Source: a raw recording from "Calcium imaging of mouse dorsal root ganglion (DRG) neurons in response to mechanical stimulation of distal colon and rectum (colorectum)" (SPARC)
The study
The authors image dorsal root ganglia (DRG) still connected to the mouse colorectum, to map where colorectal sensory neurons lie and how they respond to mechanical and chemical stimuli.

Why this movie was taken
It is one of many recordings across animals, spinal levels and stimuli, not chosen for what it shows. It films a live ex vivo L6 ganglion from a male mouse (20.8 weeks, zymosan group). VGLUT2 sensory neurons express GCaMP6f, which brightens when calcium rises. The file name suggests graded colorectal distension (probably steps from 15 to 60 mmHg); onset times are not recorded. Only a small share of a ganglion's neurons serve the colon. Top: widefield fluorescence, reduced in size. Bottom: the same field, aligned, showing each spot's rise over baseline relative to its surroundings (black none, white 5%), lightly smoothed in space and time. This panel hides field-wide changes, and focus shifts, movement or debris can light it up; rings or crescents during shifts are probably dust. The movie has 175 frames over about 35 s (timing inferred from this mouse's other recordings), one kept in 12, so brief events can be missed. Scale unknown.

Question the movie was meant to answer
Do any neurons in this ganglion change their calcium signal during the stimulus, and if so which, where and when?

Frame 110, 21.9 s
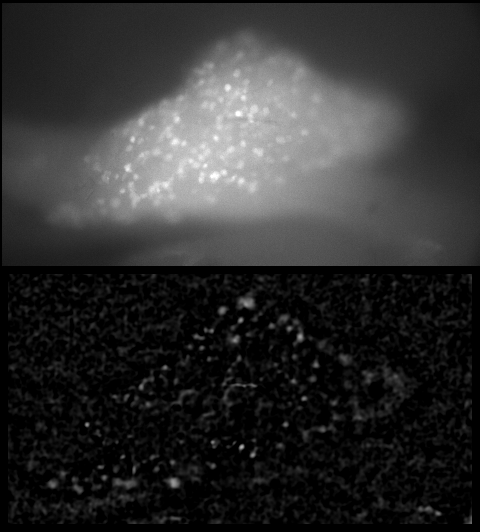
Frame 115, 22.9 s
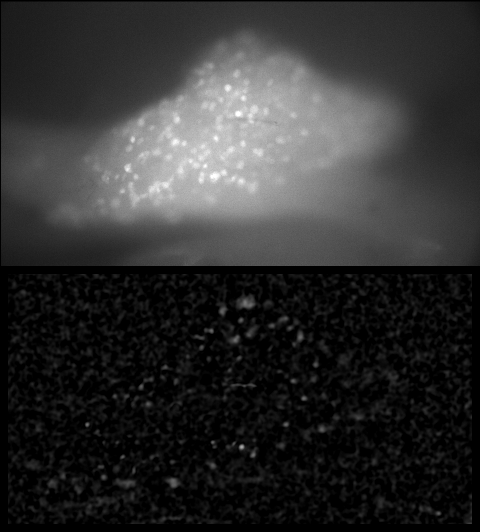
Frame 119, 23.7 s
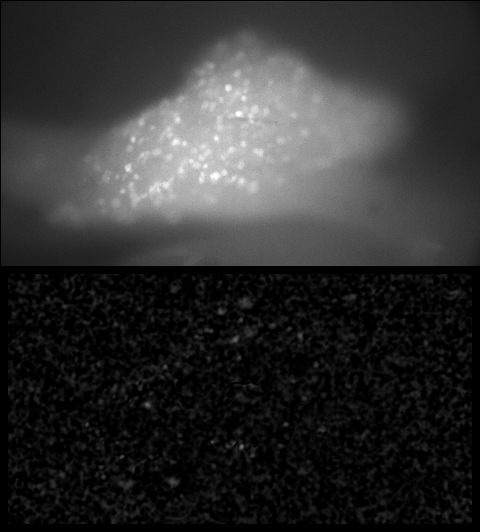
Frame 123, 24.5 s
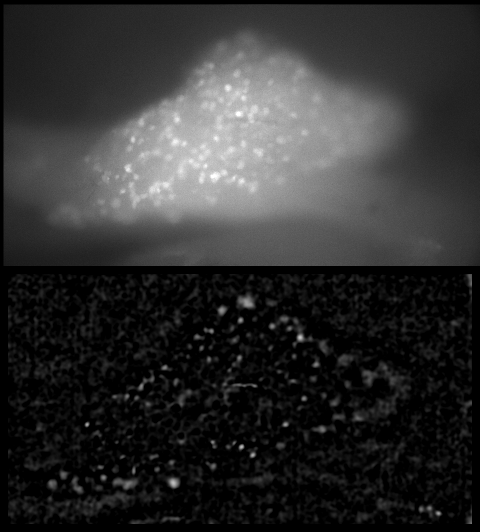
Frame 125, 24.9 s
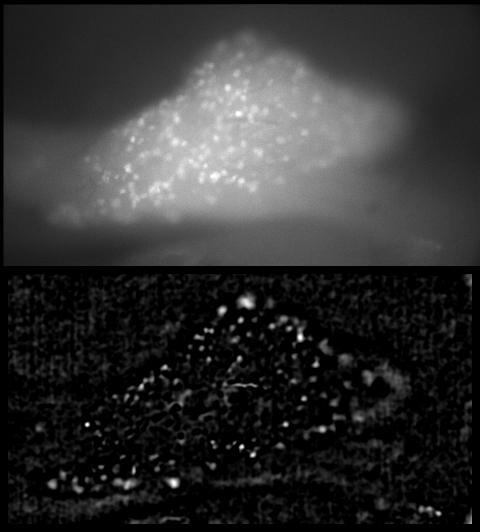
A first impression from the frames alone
The sloping-flank neuron bursts about 2 to 3 s into the two largest displacements, and again around one release. Frames and notes: the spot goes from near noise at 19.9 s to strong at 20.3 to 20.9 s, then decays. It rises again near 23.1 to 23.3 s and again at 27.1 to 27.8 s, each time with a fast onset and slower decay while neighbours do not follow. Two bursts begin about 2.2 and 2.6 s after the third and fourth shifts, and the middle one starts just as the tissue slips back near 22.9 s. No burst is reported there in the two smaller displacements. Inference: this could be a high-threshold afferent with delayed firing and an off response, or an irregular spontaneous cell, since a spot at the same place was already fading at time zero. The calcium shape is more convincing than the link to stretch.

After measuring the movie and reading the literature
One faint sensory neuron flashes twice during stretch
In a ganglion connected to the mouse colon, one faint nerve cell gave two clear calcium bursts, 2 to 3 seconds into each of the two strongest tissue shifts, but it was also active before any stretch, and one short recording cannot separate a delayed response to stretch from irregular firing of its own.

The test that would decide this, repeated distension at the same focus with recorded pressure, cannot be run here: there is one cell in one trial.

That cell, faint and on the sloping flank, does produce two real bursts. At 20.1 and 27.2 s a soma-sized spot brightens over a few frames and fades over about two seconds. Each time it is the largest change in the ganglion, and it appears in raw frames before registration. Focus and position barely change then, and neither smoothing nor keeping one frame in 12 could create it. That it is a neuronal calcium rise is a strong inference.

The tissue's own displacement shows four five-second steps of growing size from about 5.0, 11.3, 17.7 and 24.3 s, matching the published 15 to 60 mmHg protocol. Both large bursts begin two to three seconds into the last two, as first reported.

Two other claims fail. The cell is not silent in the smaller steps: it jumps at 5.0 s and rises from 13.3 s in the second step, and it jumps again at 17.1 s in a gap. At 5.0 and 17.1 s none of 466 control spots jumped as much, although small jumps as such are common. The off response near 23 s is matched by 3.9% of controls while the tissue slides back, so it cannot be told from movement.

Whether stretch causes the bursts is untested. Five of seven jumps fall in steps that fill 56% of the movie (p=0.33), and the overall signal does not follow the steps (p=0.37). Against my reading, two random bursts would match latency in the two largest steps in only 1.0% of draws, or 5.6% for any two steps, and fluid flow at the same focus gave no large burst. Yet in both recordings this cell alone starts bright and fades before any stimulus. That points to ongoing activity, or to this cell reacting to the light. Irregular cells exist in another mouse: one jumped 11 times, six inside steps.

Ongoing activity loosely aligned with the steps is the best reading (about 60%), a delayed afferent next (about 30%). Both kinds are established: high-threshold colorectal afferents in PMC7991386, and spontaneous transients in sensory ganglia in PMC11017743. Only the two-to-three-second delay would be new, and one cell in one trial is too thin to claim it.

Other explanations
1. Colonic afferent excited by distension with a delay (about 30%). For: 2 of 2 large bursts mid-step in the largest displacements; rise 2 s into step 2; no large burst under shear. Against: bright before the first step, jump in a gap (17.1 s), one trial, colonic origin unknown. A strict high threshold is further weakened by the events at steps 1 and 2. Comparison spot 232,72 in Lyr2 rises at 4 of 4 step onsets within 1 s and falls after each release, but focus also changes then, so it is only an apparent responder.

2. Firing driven by delayed colon contraction (about 7%). Fits a variable delay. Neither contraction nor pressure was recorded; speculative.

3. Motion, focus, dust or processing artefact (about 3% for the two large bursts). Registration was tested: the bursts are in raw frames. The supplied panel's smoothing and normalisation were avoided. Keeping one frame in 12 cannot create a multi-frame rise and decay, but it can miss brief events and blur onset by about 0.2 s. For the 22.9 s event and the slow plateau, movement or focus remains possible, so an off response is not established.

4. Response of this one cell to the excitation light switching on. Could explain the decay at time zero in both Lyr1 movies, not the bursts. Not excluded; no other cell does it.

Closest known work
Nearest: PMC7991386 (opened): same laboratory, preparation, indicator and step protocol; defines high-threshold muscular afferents (respond at 30-60 mmHg). Differs: no delayed or off bursts in the passages read. What would be left as new is the 2-3 s delay alone, and that is seen in one cell, one trial.

PMC6513768 (opened): same approach, 791 colorectal afferents, 18.2% of L6 ones high-threshold; the Figure 3B caption says graded distension responses are shown. Says firing at threshold is only a few spikes during a stimulus lasting seconds. Differs: classifies by pressure, not latency, in the passages read.

PMC11017743 (opened by keyword): spontaneous calcium transients imaged in ganglion neurons of inflamed mice. Same kind of ongoing activity; differs in being L4, in vivo, GCaMP6s, no colon.

PMC3791392 (opened by keyword): maintained stretch of mouse colon gives ongoing calcium discharge in spinal afferent endings. Differs: endings, not somata; maintained, not stepped.

PMC13254814 (opened by keyword): bladder afferent classes; my search words found only reference-list text.

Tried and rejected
Using Lyr2 distension as a repeat: different focus, and an injected burst blurred by 6 px would be only 1.4 SD. Deciding whether Lyr1 and Lyr2 were recorded together: displacement correlates at 0.96 but brightness fluctuations do not (r=0.09); unresolved. Exponential fits of burst decay hit their bounds, so no time constant is claimed. A 7-s rhythm: rises at 13.3, 20.1 and 27.2 s, but the hinted rise near 35 s is within noise; not claimed. General bleaching or light response as the cause of the bright start: no other blob falls as much. Jumps of 3 SD as evidence: control spots have a median of 2 each, and 6.9% have 7 or more as this spot does, so the number of small jumps proves nothing. Searches for delayed onset or off responses in colorectal afferents gave no direct match among the results shown.

